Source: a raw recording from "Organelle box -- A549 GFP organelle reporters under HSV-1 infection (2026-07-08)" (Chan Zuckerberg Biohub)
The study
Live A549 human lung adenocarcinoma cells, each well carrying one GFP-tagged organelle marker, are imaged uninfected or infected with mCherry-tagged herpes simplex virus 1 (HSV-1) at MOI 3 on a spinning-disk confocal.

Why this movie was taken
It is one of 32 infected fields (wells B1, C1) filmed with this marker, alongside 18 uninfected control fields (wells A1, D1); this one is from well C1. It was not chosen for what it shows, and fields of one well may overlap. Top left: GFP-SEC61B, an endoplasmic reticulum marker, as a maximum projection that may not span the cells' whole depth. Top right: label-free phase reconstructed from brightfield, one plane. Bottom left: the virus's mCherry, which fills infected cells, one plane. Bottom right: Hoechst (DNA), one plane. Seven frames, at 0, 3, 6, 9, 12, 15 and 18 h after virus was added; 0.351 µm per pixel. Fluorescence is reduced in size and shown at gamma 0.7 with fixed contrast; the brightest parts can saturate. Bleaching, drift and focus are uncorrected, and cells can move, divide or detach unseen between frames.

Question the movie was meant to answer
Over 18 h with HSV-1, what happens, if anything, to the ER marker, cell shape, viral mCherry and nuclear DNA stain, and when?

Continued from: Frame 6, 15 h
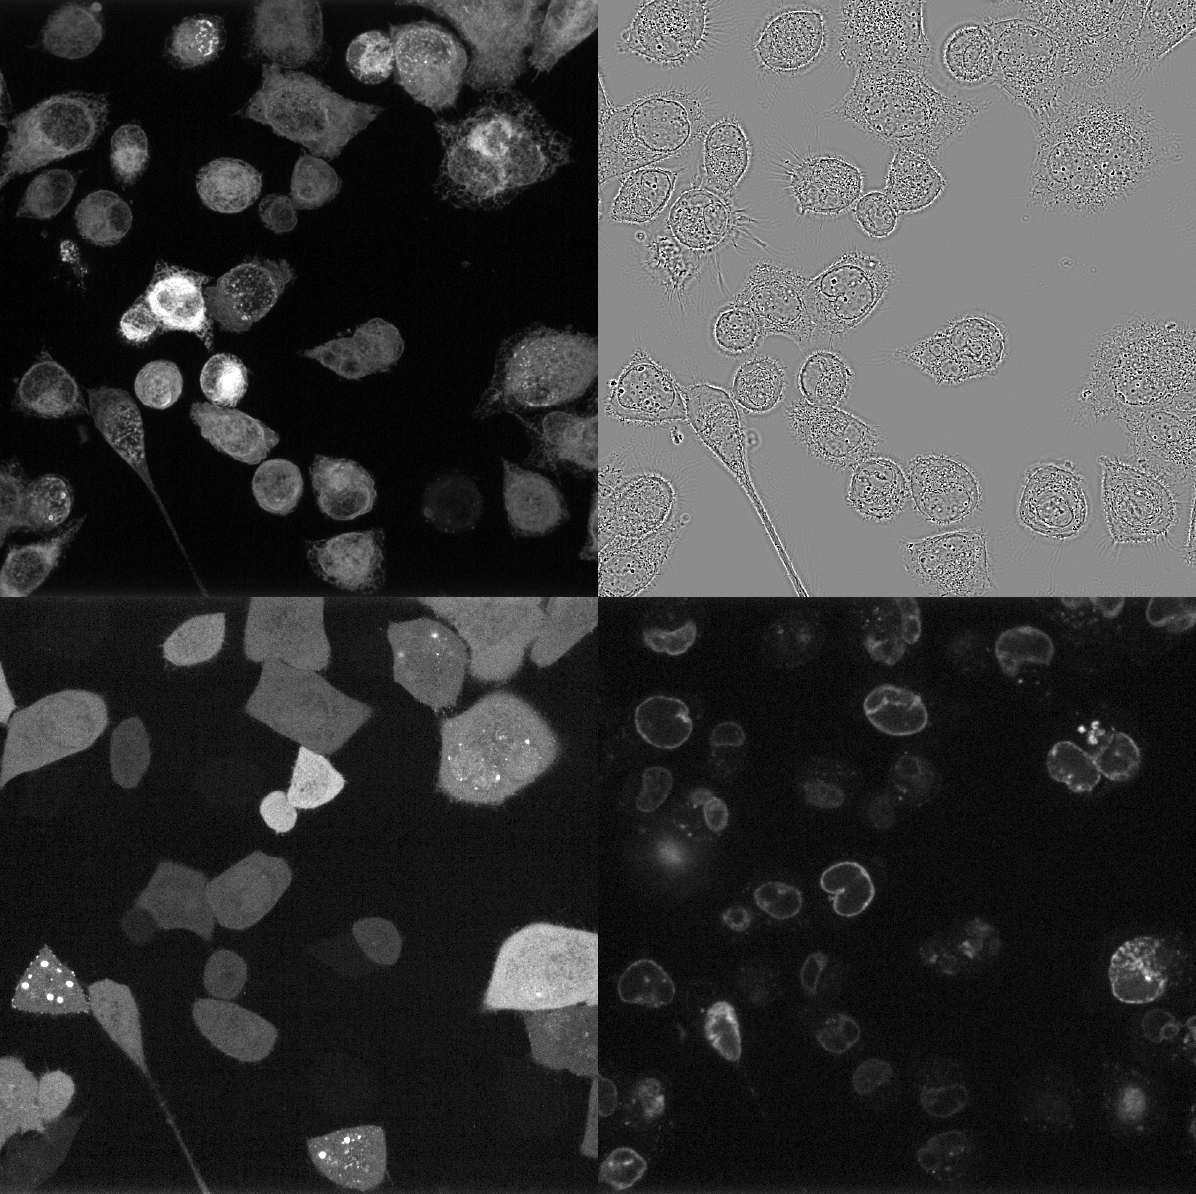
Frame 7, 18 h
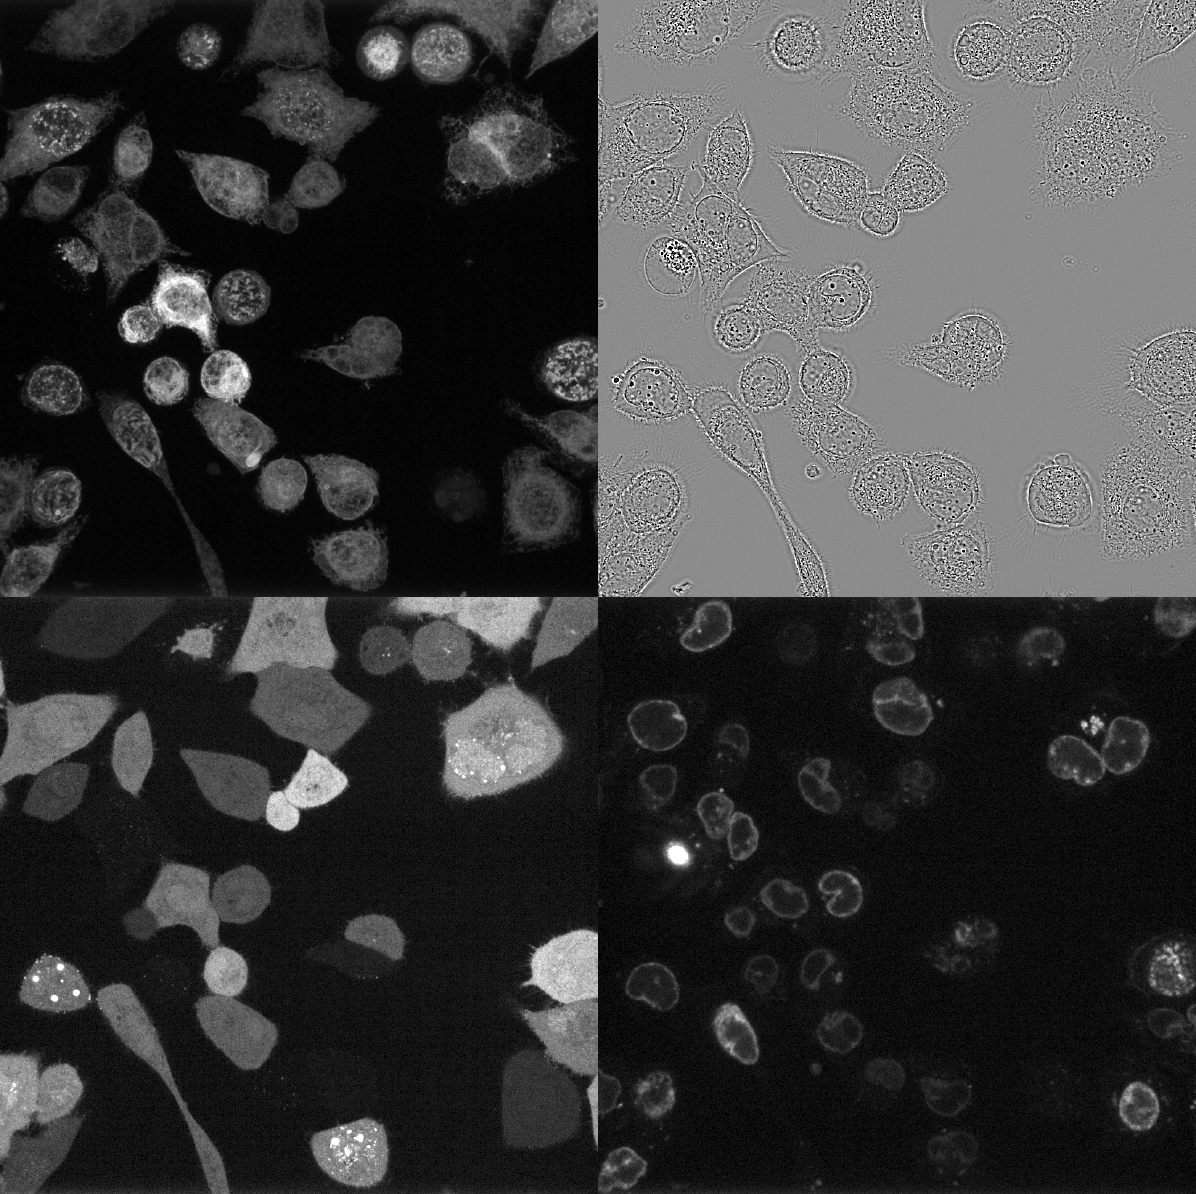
HSV-1-infected cells are now reorganising their ER on a wider scale. GFP-SEC61B has broken into coarse patches in the C-shaped-nucleus cell, the bright cell at the right edge and the upper pair, all of which are round. Spread positive cells, such as the left-hand one, also have patches over their hollow nuclei, so rounding alone cannot explain them; ER clustering, fragmentation, nuclear-envelope remodelling or lysosomal uptake could. Other infected fields show the same foci over nuclei at this time, including in spread cells, and uninfected interphase cells do not, which ties the change to infection.

Viral mCherry is still rising, with several new weak positives, and in the large cell it is more concentrated in both nuclear regions than in the cytoplasm. Hollow Hoechst rims persist, although the C-shaped nucleus has become smaller as its cell rounded.

Shape diverges: a few strongly positive cells, including the C-shaped-nucleus cell and the one at the right edge, have rounded up, but many others, including the large cell and those along the upper edge, stay spread. A near-negative cell and two weak new positives have respread, so the contraction was reversible and does not simply follow reporter level.

The dying cell's DNA is again a compact, intense mass beside its ER-marked remains, still without mCherry. In the two abutting cells, the mCherry difference has widened further.

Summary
HSV-1 delivers its genome to the nucleus and uses host transcription, ribosomes and ER to make viral products; this movie follows the consequences of that takeover. From 0 to 3 h the A549 cells divided and migrated with no detectable viral mCherry. Between 3 and 9 h the population contracted, from about 60% to 39% of the field, then levelled off; most cells contracted before mCherry was visible. One cell showed faint mCherry at 6 h. Expression then spread, to roughly ten cells at 9 h, nearly twenty at 12 h and just under thirty at 15 h, still rising at 18 h. From 9 h, chromatin in positive cells moved to the nuclear rim around hollow, often enlarging interiors, as expected if replication compartments expand and displace it; no replication marker confirms this. The ER stayed continuous in most positive cells until late, coarsened in the large cell by 9 to 12 h, then gathered into foci at 15 h and broader patches at 18 h, often over the nucleus. A few strongly positive cells finally rounded up, while others stayed spread or respread. One cell without detectable mCherry condensed its DNA at 9 h and apparently died; nearly all others remained attached.

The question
The movie and the uninfected fields largely answer it. The order is clear: contraction comes first, at 3 to 9 h; mCherry appears at 6 to 9 h and climbs through 18 h; Hoechst rims and hollow nuclei appear at 9 h and are widespread by 15 h; GFP-SEC61B clusters mainly at 15 to 18 h, in several but not all positive cells. In three uninfected fields cells kept spreading and dividing toward confluence, nuclei stayed textured, and no interphase cell showed clustered ER over its nucleus; two other infected fields, one from another well, repeated all four changes. Contraction is therefore linked to the infected wells, but not to reporter level cell by cell, and some cells later respread; whether viral genes or something else in the inoculum drives it is not shown. Three-hour sampling limits timing, and single-plane Hoechst and mCherry cannot establish DNA loss or true onset.

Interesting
1. Sister cells diverge. The bright-ER pair born by 3 h differs at 18 h: one is clearly positive, the other nearly negative. A second pair, formed between 9 and 12 h by a faintly positive cell, starts equally dim but differs several-fold by 15 h; its small, uneven DNA bodies suggest a faulty division. Unequal partition of viral genomes, unequal host DNA or later infection could explain it. Moderately sure, since tracking spans gaps; test by faster imaging with labelled viral genomes.

2. ER foci lie over nuclei. At 18 h GFP-SEC61B spots or patches fall over hollow nuclei in several cells, both spread and round, and the same appears in other infected fields. They could mark nuclear-envelope remodelling, perhaps linked to capsid egress, since virions can accumulate in the joined perinuclear and ER space (PMC6080407), or ER above the nucleus. The pattern is clear but its depth is not, because this is a projection; test with z-stacks, lamin staining and electron microscopy.

3. mCherry bodies coarsen. In two cells, fine puncta at 9 h became a few large bodies, by 12 h in one and by 15 to 18 h in the other, while most cells stayed diffuse. Lysosomal accumulation, aggregation or engulfed infected debris are possible. The change is clear, its cause a guess; test with lysosome dye, acidification blockers and photobleaching.

